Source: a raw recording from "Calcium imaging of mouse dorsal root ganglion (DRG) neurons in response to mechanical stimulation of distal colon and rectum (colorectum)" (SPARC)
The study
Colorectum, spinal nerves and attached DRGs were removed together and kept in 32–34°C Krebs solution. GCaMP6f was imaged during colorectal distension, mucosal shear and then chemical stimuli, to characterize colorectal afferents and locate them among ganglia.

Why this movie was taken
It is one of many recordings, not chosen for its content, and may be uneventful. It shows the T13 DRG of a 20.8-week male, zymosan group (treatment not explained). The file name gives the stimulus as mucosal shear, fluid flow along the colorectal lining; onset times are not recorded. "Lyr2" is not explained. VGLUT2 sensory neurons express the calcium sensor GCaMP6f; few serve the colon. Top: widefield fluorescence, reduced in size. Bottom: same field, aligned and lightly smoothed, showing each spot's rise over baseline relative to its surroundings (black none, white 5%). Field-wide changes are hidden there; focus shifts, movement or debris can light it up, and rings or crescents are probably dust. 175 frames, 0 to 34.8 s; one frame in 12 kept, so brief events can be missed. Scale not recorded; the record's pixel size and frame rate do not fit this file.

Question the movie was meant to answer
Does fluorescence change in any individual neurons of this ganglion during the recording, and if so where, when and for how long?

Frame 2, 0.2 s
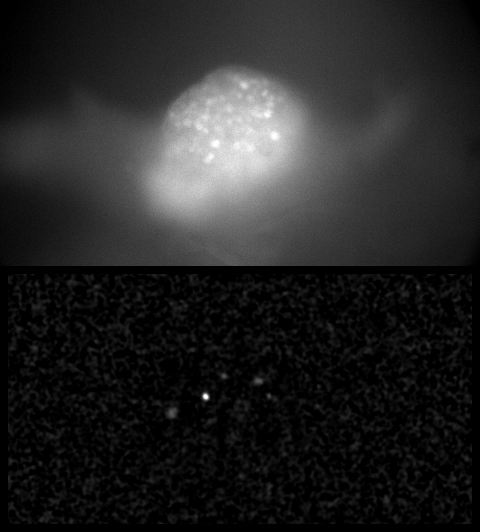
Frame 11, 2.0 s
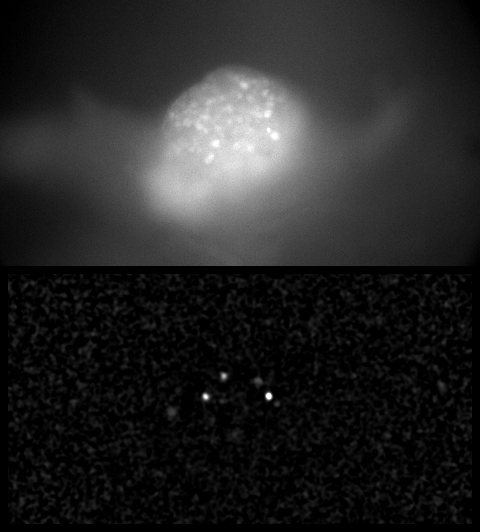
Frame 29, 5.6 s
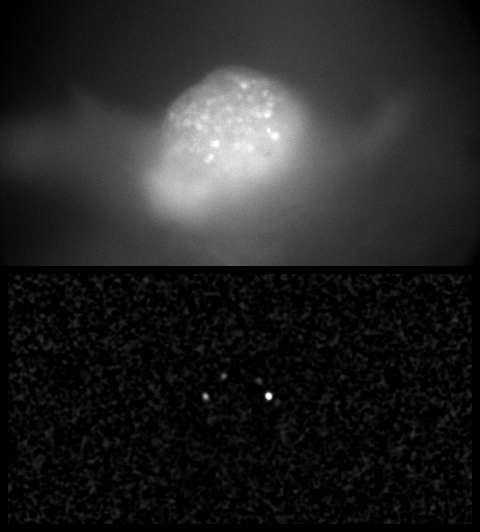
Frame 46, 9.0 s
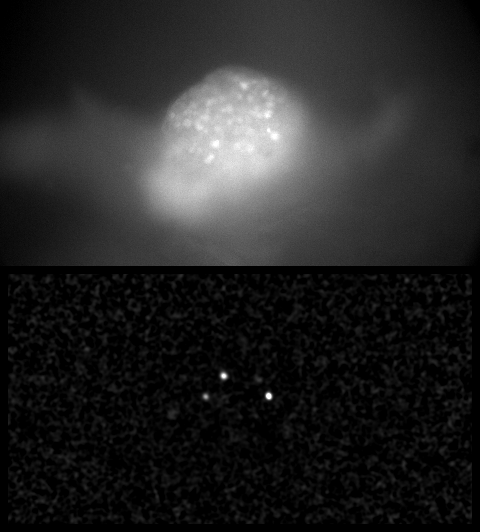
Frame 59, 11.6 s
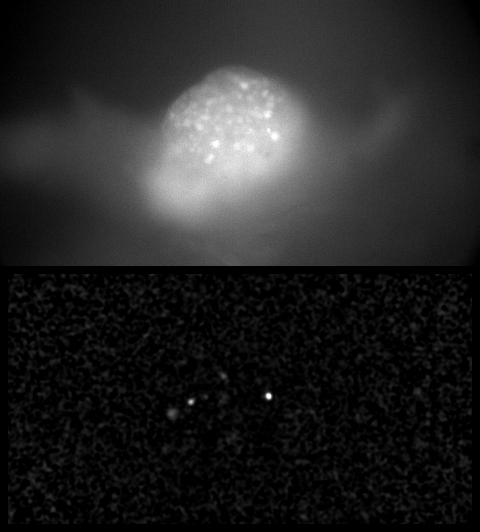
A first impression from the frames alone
One neuron holds a near-maximal calcium plateau for about 14 s, then empties in stages with a late rebound. Seen: the spot climbs over about 1 s from 0.2 s, stays at the display ceiling to about 15.4 s while its raw signal slips after 8-10 s, drops to about 17.2 s, rebounds slightly near 18.2 s, and is a trace by 19.8 s. Known: in a related colorectal DRG preparation, GCaMP6f recovers within 1-2 s of evoked spikes (PMC6513768). Inference: firing was sustained and slowly adapting, with a few late spikes. It is the only strong bout whose rise and fall were both recorded, so it is the best candidate for a stimulus-locked, slowly adapting afferent. Intrinsic ongoing firing fits equally well, and the companion recording found this cell already high at its start. Prolonged calcium release or slow mitochondrial efflux could also shape the plateau and tail.

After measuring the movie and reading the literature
Sensory neuron's long bout precedes gut flow
One mouse sensory neuron really was active for about 15 to 20 seconds, but its flat top is saturation in the file, and tissue movement suggests that it began about four seconds before the fluid flow and faded while the flow was still on, so it was probably not driven by the flow.

Three tests that would settle the cause could not be run: alignment to the valve log, full-rate unclipped data, and a nerve block. What follows concerns one cell.

The event is real. The spot at (130,268) is cell-shaped, stays in place and rises about 17.5% over its raw resting brightness, beyond any of 324 comparison patches, while background and registration stay flat. Raw frames are not time-averaged, so smoothing did not create it.

Its shape is not what it seemed. Both panels clip: between 2 and 10 s, 80-97% of core pixels sit at the top of the 8-bit scale. Unclipped rim pixels peak at about 2-3 s, lose roughly a third by 12-14 s, then drop faster. It is a declining bout, not a near-maximal plateau. The rebound at 18 s appears in core and rim but is borderline (p=0.042 and 0.054).

Did gut flow cause it? Onsets are not logged, but the tissue moves under stimulation, as the group's paper says. Displacement forms four phases of about 5-6 s in both distension movies, as the published 5-s pressures predict, and in both T13 shear movies it steps at about 5 s and reverses at 26.6-26.8 s. If these mark the stimulus (inference), this bout began about 4 s before flow and faded in the middle of it. The same cell had two long bouts in a distension recording, one already running at the start. Across the four recordings of this ganglion, 13 of 28 active site-recordings were active before the first step, and 5 of 46 visible onsets fell within 2 s after an ON step, against 7.2 expected by chance.

Some measurements point the other way. In the distension recording, one of this cell's three visible onsets follows a pressure step by 0.4 s, and a fall starts near another. A tiny bump at 27 s coincides with the flow-off movement. The sister shear movie shows no bout at this site, but is defocused there.

Published single-spike transients last 1.3 s and sum above 0.5 Hz, so 15 s of elevated signal most simply means repeated spikes. That is inference. Slow calcium clearance may stretch the tail (tau about 3 s), but an accelerating fall does not suit a single early load.

Spontaneously active DRG neurons in inflamed animals have already been imaged and silenced with lidocaine (PMC11017743). This is another instance of a known kind in a visceral preparation; the passages read in the source paper do not describe it. Zymosan cannot be credited and colonic innervation is unproven. The practical point is modest: clipping hides shape, and a bout that begins before the stimulus could be mistaken for a response.

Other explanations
1) Shear-locked slowly adapting afferent (the reader's lead candidate): about 0.08. Against: onset 0.2-0.4 s versus first displacement 4.8-5.6 s; decay during the inferred flow; 0 of 6 visible onsets in this movie follow the step within 2 s (0.35 expected, so uninformative alone); bouts under distension. For: the clock is inferred.
2) Slow calcium handling after a brief load (store release, mitochondrial efflux): about 0.15. For: rim declines from an early peak; late tau about 3.1 s against a 1.3 s spike width; sparse sampling hides spikes. Against: the fall steepens after about 14.5 s, a probable rebound, and re-rising in Lyr2_2.
3) Artefact of focus, motion, debris: about 0.02 for the bout. Against: fixed cell-shaped spot, shifts of 0.2 px or less, no step at onset or fall, same site in Lyr2_2. Saturation does explain the FLAT TOP (about 0.95).
4) Aftermath of an unseen earlier stimulus or handling: about 0.05; not testable, though the cell was nearly at baseline at 0 s.
5) Partial modulation by distension in Lyr2_2 (late bump at 25 s, fall near 18.4 s): not excluded; one movie only.

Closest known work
PMC11017743 (opened at key passages), the nearest: in vivo GCaMP6s imaging shows spontaneously active DRG neurons in inflammatory pain, silenced by lidocaine on the nerve. Same: ongoing calcium activity in single ganglion neurons. Differs: somatic L4 DRG, GCaMP6s, in vivo, minutes long, block control. Left as new: only a single instance in a T13 ganglion attached to colorectum, without block.
PMC6513768 (opened): lumbosacral colorectal DRG; GCaMP6f returns to baseline in 1-2 s and sums above 0.5 Hz, so the reader's citation is correct. Evoked responses; ongoing bouts not found in the passages read.
PMC7991386 (opened): same system including T13; evoked responses; single-spike width 1.31 s.
PMC12140901 (abstract only): clustered spontaneous firing of adjacent neurons after nerve injury.
PMC7811974 (abstract only): spontaneous activity in rat C-nociceptive DRG neurons in colitis, recorded in vivo.

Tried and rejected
Flat plateau as biology: rejected, raw clipping. Neighbour as brightness control: of little use, it is saturated. Rim split by direction: same downward trend but noisy, so pooled without the neighbour's side. Lyr1 and Lyr2 as simultaneous two-camera views: not supported, the neuron at (109,224) differs in timing (distension correlation -0.57). Whole-image phase correlation gave shifts of 0.2 px or less with hints of steps; the gradient fit in a check made them clear, in relative units. Automatic peak-finding in a check picked the bright neighbour in the Lyr1 movies; replaced by fixed positions in a check. Spot (139,270) in the sister shear movie is 9 px away and was not taken as this cell. Raw correlation of the site between the shear movies is 0.72, but the Lyr1 signal there is a slow drift of about 5 levels, not a bout. Small bump at about 27 s coincides with the 26.8 s displacement reversal: motion or a small off-response, unresolved. Single-exponential fit leaves structured residuals. Zymosan versus saline: not tested.

